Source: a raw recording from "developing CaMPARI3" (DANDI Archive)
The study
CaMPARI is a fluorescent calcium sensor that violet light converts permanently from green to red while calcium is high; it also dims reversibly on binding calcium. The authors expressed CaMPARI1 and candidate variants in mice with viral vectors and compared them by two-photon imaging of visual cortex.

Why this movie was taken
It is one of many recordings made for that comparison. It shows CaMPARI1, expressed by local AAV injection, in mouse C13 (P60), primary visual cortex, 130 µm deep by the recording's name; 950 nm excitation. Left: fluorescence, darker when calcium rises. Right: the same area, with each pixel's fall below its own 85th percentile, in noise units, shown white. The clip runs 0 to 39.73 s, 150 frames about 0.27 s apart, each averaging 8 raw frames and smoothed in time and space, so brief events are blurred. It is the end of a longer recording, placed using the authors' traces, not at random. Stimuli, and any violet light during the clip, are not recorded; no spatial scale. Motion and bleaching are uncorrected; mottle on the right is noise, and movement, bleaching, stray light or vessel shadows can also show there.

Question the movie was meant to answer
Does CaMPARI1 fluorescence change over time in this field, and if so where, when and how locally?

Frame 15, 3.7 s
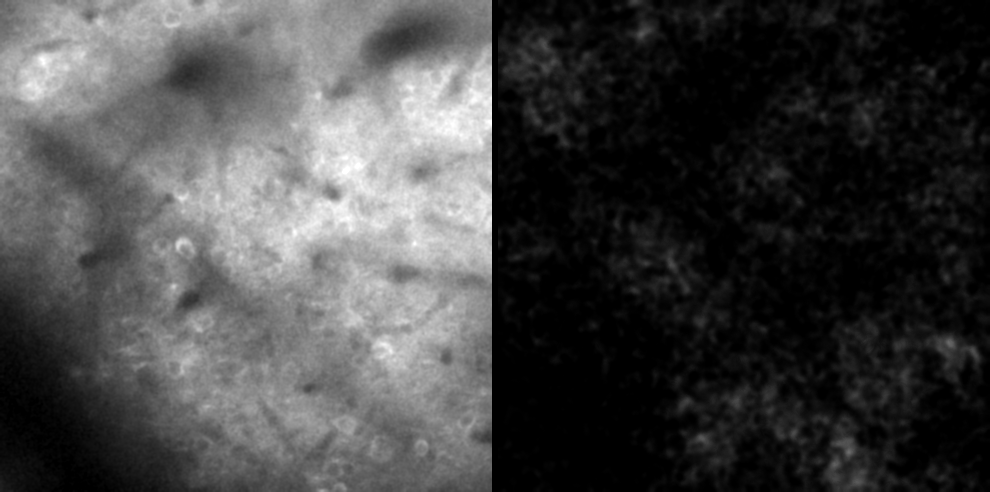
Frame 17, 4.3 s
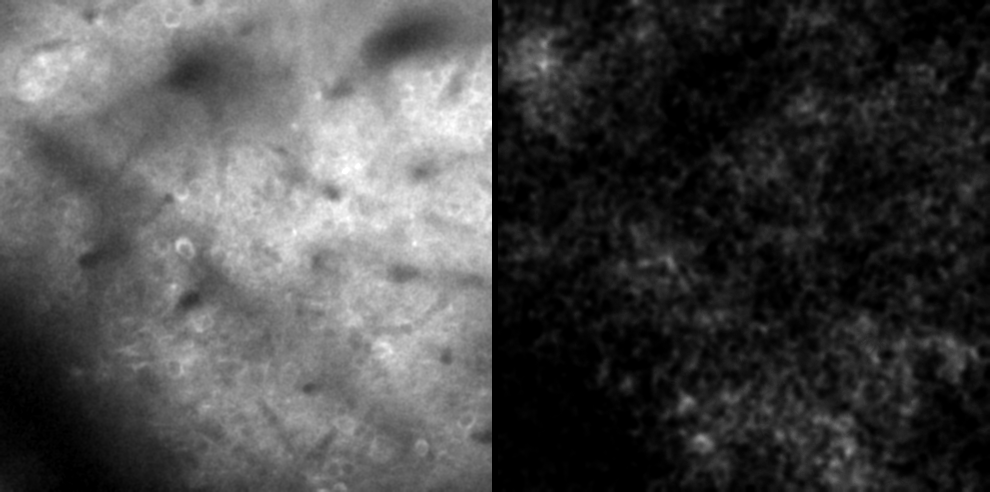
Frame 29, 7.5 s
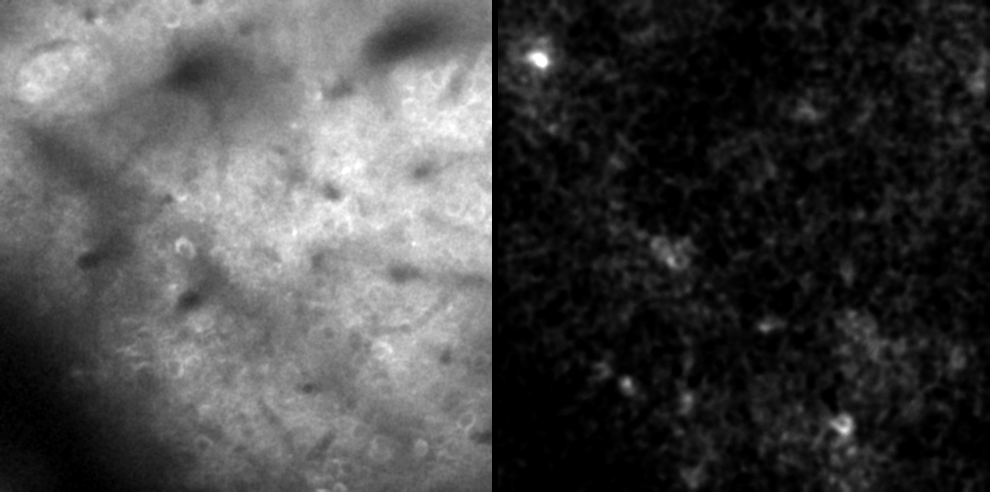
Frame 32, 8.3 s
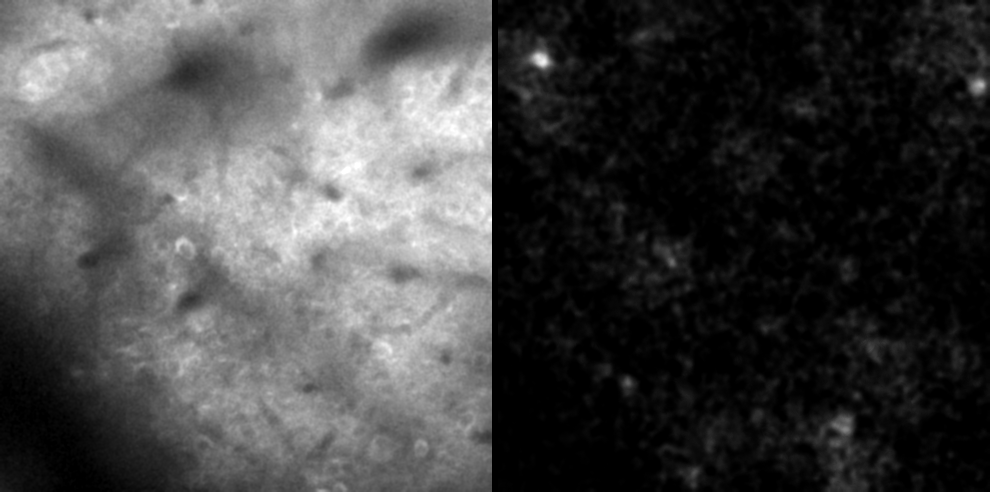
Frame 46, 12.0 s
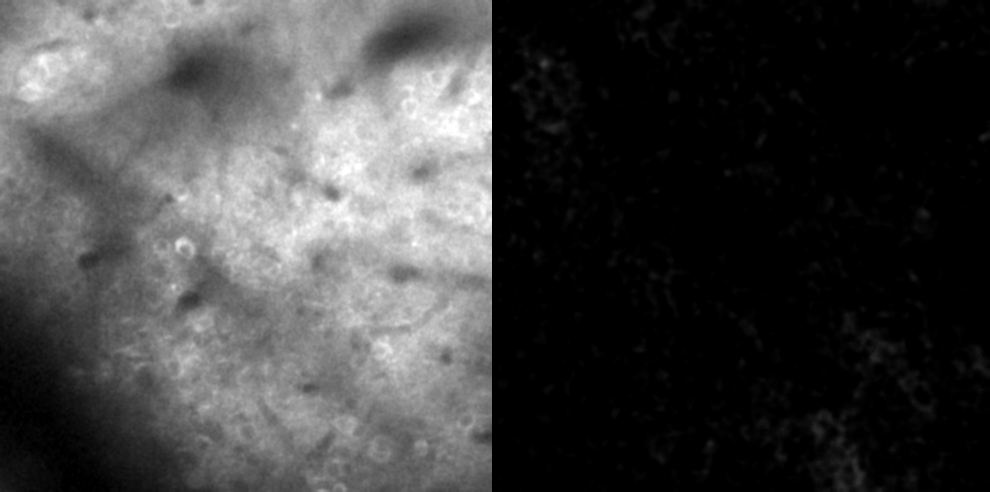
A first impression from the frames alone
Waves about 12 s apart, each with a sustained phase and a steep end. Seen: large waves at about 3.7 to 8.2, 15.9 to 20.4 and 27.3 to 32.3 s, with a further rise from about 38.9 s. The spacing is close to constant and the first two waves end abruptly. Inference: a timed external stimulus is likelier than arousal, but no stimulus is recorded with the file. If so, the timing could be reconstructed from the neuropil alone, making this and sister recordings usable for tuning analysis.

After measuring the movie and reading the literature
Field-wide dimming follows an unlogged 12-second timer
Mouse visual cortex dims by a few per cent about every 12 seconds, at the same clock time after recording start in six recordings from four mice, which points to an outside timer, probably the lab's usual 4 s moving stripes and 8 s blank screen; no stimulus log was available to prove it.

Limits first. No stimulus log, stimulus-free recording, full-length file or calcium-insensitive channel was available. What caused the waves, and how much of the field-wide dimming is calcium rather than blood absorption, is therefore inferred.

CaMPARI dims when calcium rises. In this clip the labelled V1 field dims three times and begins a fourth. Steepest falls are at 3.87, 15.87 and 27.87 s in all four quadrants, with depths of 3-5%. Nearly every block takes part in proportion to its brightness, and neuropil with responding cells masked still falls 3-5%. The reader's shape description holds only partly: 2 of 3 waves have a clear off-edge, one has a plateau, and recovery is slower than the fall. Of 24 sites picked for their dips, 6 respond in all three waves and 6 clearly favour one. Changing grating direction would do this, but so would trial-to-trial variability.

Timing across recordings was decisive. Raw frame numbers place each clip within its own recording. Arousal would have no fixed phase from recording start, yet a template from the main clip predicts 5 of 5 other movies (mean r 0.67, p about 0.0003). Six clips from four mice share a 12.02 s period at one phase, p about 0.001 when phase is randomised by mouse. By trial, 16 of 17 cycles drop before detrending, and 13 of 13 in five movies drop by more than 1% after it. The one movie labelled as visually stimulated falls at 8.2, 20.2 and 32.2 s. Excerpts were chosen for dips, but their starts fall at scattered phases, so selection cannot create the alignment.

Some measurements fit less well. One C8 cycle rose slightly before detrending, one C5 fall came early, lags vary by more than a second, and small dips fall off the grid. Spontaneous activity probably coexists. The recording length fits about 26.8 cycles, not 40 trials.

The record stores no timing and no CaMPARI3 paper was found. The nearest paper opened, PMC9871923, imaged CaMPARI1 in V1 at 950 nm with 4 s gratings and 4 or 8 s grey; PMC6202339 used 4 s and 8 s. Coherent neuropil responses to gratings are known (PMC5519560).

An external timer is well supported; gratings are likely but unproven. The reader's further idea, tuning analysis from neuropil timing, is supported only for onset times, since direction is not recovered. What is new is a recoverable clock in six recordings, good to about 1 s. The biology is ordinary evoked activity.

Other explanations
1. Arousal or spontaneous slow waves. For: off-grid dips, irregular C5 and C8 trials. Against: cannot give the same phase from recording start in 6 of 6 movies and four mice. About 2% for the 12 s component; it probably adds the irregular part.

2. Stray monitor light or another additive offset. Against: in 6 of 6 movies brighter pixels fall by more units than darker ones, and single cells differ between waves. About 2%.

3. Stimulus-locked blood-volume absorption. For: dims everything in proportion, shares the timer, and cannot be separated without a calcium-insensitive channel; the main movie's steepest fall is 1.2 s after the inferred onset. Against: cell-specific dips beyond local neuropil, and D5 falls within about 0.2 s of the inferred onset (smoothing and a 1 s phase uncertainty weaken this). About 10-15% that it is a sizeable part of the field-wide dimming, 3% that it is the main cause.

4. Another timed event: violet light at 1 s on, 11 s off (same 12 s period), laser modulation, or a different visual stimulus. For: the period alone does not separate these. Against: half-widths of 4.5-5.3 s suit a 4 s event, no flash is visible, cells differ. About 3% for violet light or laser; a visual stimulus other than gratings about 10%.

5. Motion, focus, bleaching. Lateral motion is at most 0.1 px, though its two axes correlate with brightness (r 0.56 and -0.60). Focus was not measured directly. Bleaching does not recover. Under 2%.

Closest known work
Nearest: PMC9871923 (passages opened). CaMPARI1 and CaMPARI2 in V1, 950 nm, 30 Hz, 4 s gratings with 4 or 8 s grey, 5 repeats, dimming during the stimulus in some neurons. Same sensor, region and method. Differs: cells rather than field-wide dimming in the passages read. Caption suggests Fig. 4A shows such CaMPARI1 traces.

PMC6202339 (passages opened): CaMPARI2, 950 nm, 4 s gratings and 8 s blank, the same 12 s cycle; neuropil corrected away (r=0.6). Caption suggests Fig. 4b shows single-cell traces.

PMC10570384 (passages opened): 4 s grating and 8 s grey during photoconversion.

PMC5519560 (passages opened): V1 neuropil responses to gratings are more reliable than neighbouring cells and spatially coherent. Same phenomenon; differs in OGB and GCaMP6s and 0.5-0.6 s stimuli.

Left as new: only that these six unlogged or partly logged recordings share a 12 s clock readable from mean fluorescence.

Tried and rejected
An 8 s cycle (suggested by 9640 = 40 x 241 frames): R2 under 0.01. Other periods 5-20 s: none close. Single-movie fits are loose, 11.4-12.8 s, so no one clip fixes the period. Refining from steepest falls gave 12.03 s with 0.60 s scatter, too coarse to tell 12.00 from 12.04 s.

Could the processing have made it? Averaging 6-12 frames and 0.3-0.4 s smoothing blur edges but cannot make a 12 s rhythm. Excerpts were placed on dips, so each clip is bound to contain one, which can inflate size; but clip starts fall at scattered phases (0.2-10.5 s of the cycle), so placement does not create a shared phase. The right panel, which depends on a per-pixel percentile, was not used for timing or size. D5 is a 124-px crop, so field-wide extent was not tested there. Direction tuning and the full-length spectrum were not testable.

